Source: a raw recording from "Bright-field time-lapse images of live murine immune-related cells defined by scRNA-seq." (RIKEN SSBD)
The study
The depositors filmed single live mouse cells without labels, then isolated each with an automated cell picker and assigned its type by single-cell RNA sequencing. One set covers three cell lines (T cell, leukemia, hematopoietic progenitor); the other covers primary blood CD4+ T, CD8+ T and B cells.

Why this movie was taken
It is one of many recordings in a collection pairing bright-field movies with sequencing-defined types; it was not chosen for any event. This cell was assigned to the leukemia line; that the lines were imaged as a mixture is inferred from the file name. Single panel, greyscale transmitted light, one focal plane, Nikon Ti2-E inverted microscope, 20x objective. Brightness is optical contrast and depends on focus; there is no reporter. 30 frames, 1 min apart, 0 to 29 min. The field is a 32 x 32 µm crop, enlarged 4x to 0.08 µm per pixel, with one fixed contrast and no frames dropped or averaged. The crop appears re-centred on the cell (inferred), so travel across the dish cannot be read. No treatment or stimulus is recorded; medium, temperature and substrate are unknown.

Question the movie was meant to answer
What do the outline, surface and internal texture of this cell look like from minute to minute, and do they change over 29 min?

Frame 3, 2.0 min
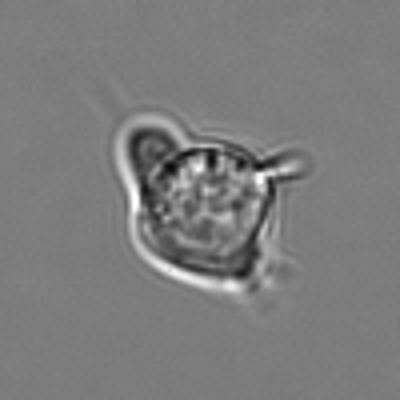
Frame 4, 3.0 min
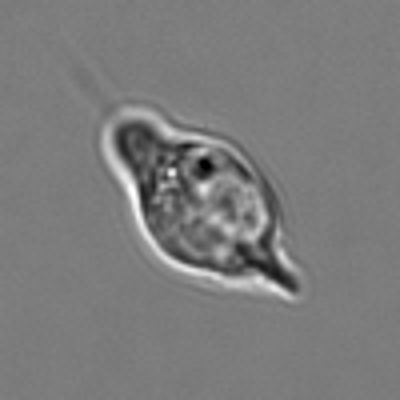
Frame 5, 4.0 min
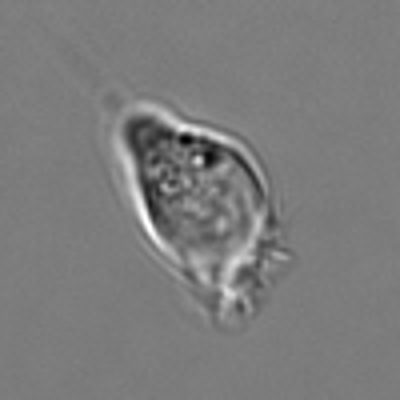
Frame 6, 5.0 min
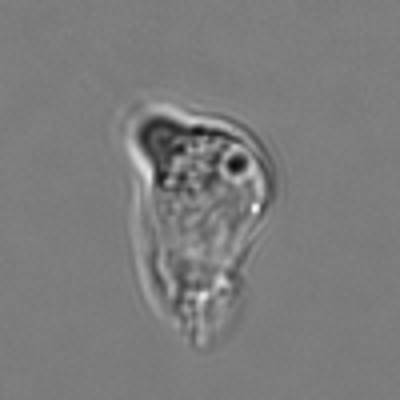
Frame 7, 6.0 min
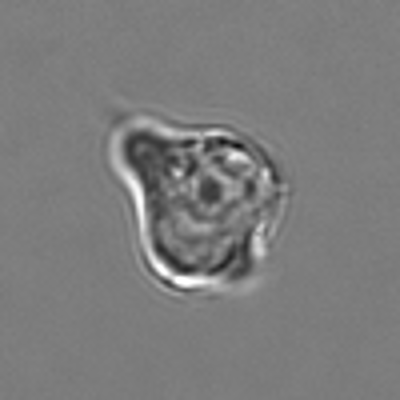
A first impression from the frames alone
Long-lived tether may slope out of the focal plane and connect to something outside the crop. Seen: a paired-line fibre is visible at most times from 2 to 28 min, keeps nearly one direction (about 20 degrees of drift) while the front swings widely, and reaches the crop edge at some times without a visible end. It often appears as two parallel blurred lines, while the cell margin nearby can be sharp. Established: a thin transparent fibre out of focus can produce paired fringes, and uropods and their fibres can sit at a different height from the cell body. Inference: the fibre may climb or descend to a distant anchor, such as the substrate or another cell as a nanotube, and act as a mechanical mooring for the rear. The tight crop hides the anchor.

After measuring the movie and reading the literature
Leukemia cell's rear fibre traces its path
A crawling mouse leukemia cell trails a thin, slightly out-of-focus fibre back along the path it has taken, and in the last minute of this one film it appears to shift about 20 micrometres backward in the fibre's direction, which could be a pull by the fibre or a chance drift.

Migrating white cells often drag a rear process, and it is hard to know whether it is a loose tail or is holding on to something. The first reader proposed that the faint double-lined fibre behind this leukemia cell slopes out of focus to an anchor beyond the crop. The direct tests, seeing the far end, a z-stack or cutting the fibre, cannot be run here.

The fibre is real. It leaves the rear lobe in most frames from 2 to 28 min, with no such line ahead of the cell in 29 of 29 frames. It nearly vanishes at 12-13 and 18 min, so it may be several fibres in turn. Its fringes suit a thin object a few micrometres off focus (a rough model), but their spacing hardly changes along its length: defocus is supported, a slope only hinted. It meets the crop limit in 8 of 27 frames.

The useful new step was to recover travel across the dish from the faint background, using a static same-plate cell as control. The cell moved 63 um in 28 min. The fibre points back along that path, with a median deviation of 3.8 degrees in 20 frames, but 25-29 degrees off in f24-26. Its steady direction mainly reflects a steady path. The rear is not held in place; it advances about 65 um.

In the last minute the rounded cell appears about 20 um further back, within about 2 degrees of the fibre's axis, and the fibre is gone. This is one event in one cell. Of 54 registration estimates, 47 agree to a pixel, but the adjacent frame pair agrees in only 5 of 9 settings and earlier runs gave other values. Three smaller back-steps (3 of 27, against 0 and 1 of 29 in two other leukemia cells) are 17-66 degrees off the fibre and may be ordinary shortening, so they do not support a pull.

Could processing produce this? The crop is re-centred each frame, so all travel rests on registering weak background. Fourfold enlargement adds no resolution, and fringes partly come from optics and interpolation. The lab-frame average overlays frames and exaggerates collinearity. One frame a minute hides the jump itself, and handling or a delay before the last frame would look the same.

The best reading is a trailing membrane fibre. That it was anchored and pulled the cell back is inference, at about 40%. Nearest is the neutrophil trail paper (PMC7806483), where elongated uropods detach; only the single backward jump is left as possibly new. The uncropped movie would settle it.

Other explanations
1. Free trailing tail, dragged and not anchored. For: it points back along the track and its visible length does not grow with travel. Against: the single aligned jump. 40%.
2. Nanotube to another cell. No partner seen; crop cannot exclude it. 10%.
3. Detached cell drifted, or the plate was disturbed before picking, at f29->30. For: rounded cell, one event, last frame. Against: direction within about 2 deg of the fibre; the same-plate T cell shows no shift, but that it was filmed at the same moment is inferred. 35% for the jump.
4. Crop moved to a different cell in f30. Against: where a second cell should show in the overlapping windows there is only background (max deviation 5-6 against 4 grey levels in an empty corner). This relies on the registration being right. 5%.
5. Registration error at f29->30. For: 7 of 54 estimates disagree, adjacent pair 5 of 9, null peaks overlap. Against: 47 of 54 agree to 1 px. 15%.
6. Scratch or debris. Against: no line ahead, fibre turns, absent in f30. Under 3%.
7. Several short-lived fibres in succession rather than one. Not excluded, since it nearly disappears at f13-14 and f19.
8. Ordinary front retraction explains the 3 small back-steps, two of which have the front retreating most. Likely for those.

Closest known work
Nearest: PMC7806483 (opened at passages). Stimulated neutrophils elongate their uropods, which detach and leave integrin-dependent trails. Same: an elongated rear process laid behind a migrating leukocyte. Different: fluorescence on fibronectin, tail detachment rather than backward movement of the cell.
PMC12887596 (opened at passages): Dictyostelium forms retraction fibres in amoeboid migration that can float off the glass and are hard to image. Different: organism, migrasome focus.
PMC11103717 (opened at passages): retraction-fibre and migrasome imaging depends on focal plane. Different: labelled L929 cells.
PMC8833474 (opened at passages): review of nanotubes in leukemia. Different: cell-to-cell links, none visible here.
PMC10431918, PMC9630475 (abstract openings only): uropod detachment or retraction defects in neutrophils.
Left as new: at most the single backward jump of a leukemia cell along its rear fibre, unreplicated.

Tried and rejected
The first automatic fibre searches locked onto cell edges in some frames; roots were then placed by eye and fitted locally.
Anchor by line intersection: inconsistent, some points on the track.
Visible length against root position: rho 0.64 (p=0.048) for f3-12, 0.52 (p=0.10) with f13, -0.02 for f15-22, 0.58 (p=0.002) over f3-29 with a slope of only 0.07; not relied on.
Fibre contrast against rear steps: none.
The f29->30 shift in checks differed; I prefer a check because more reference frames agree, and say so as a weakness.
Reversal counts (main 6/21, others 0/16, 3/24, 4/26, 0/28) are weak: main includes the disputed last step and other2 registered poorly (14/28).
Gain-3 views were saturated and not used.

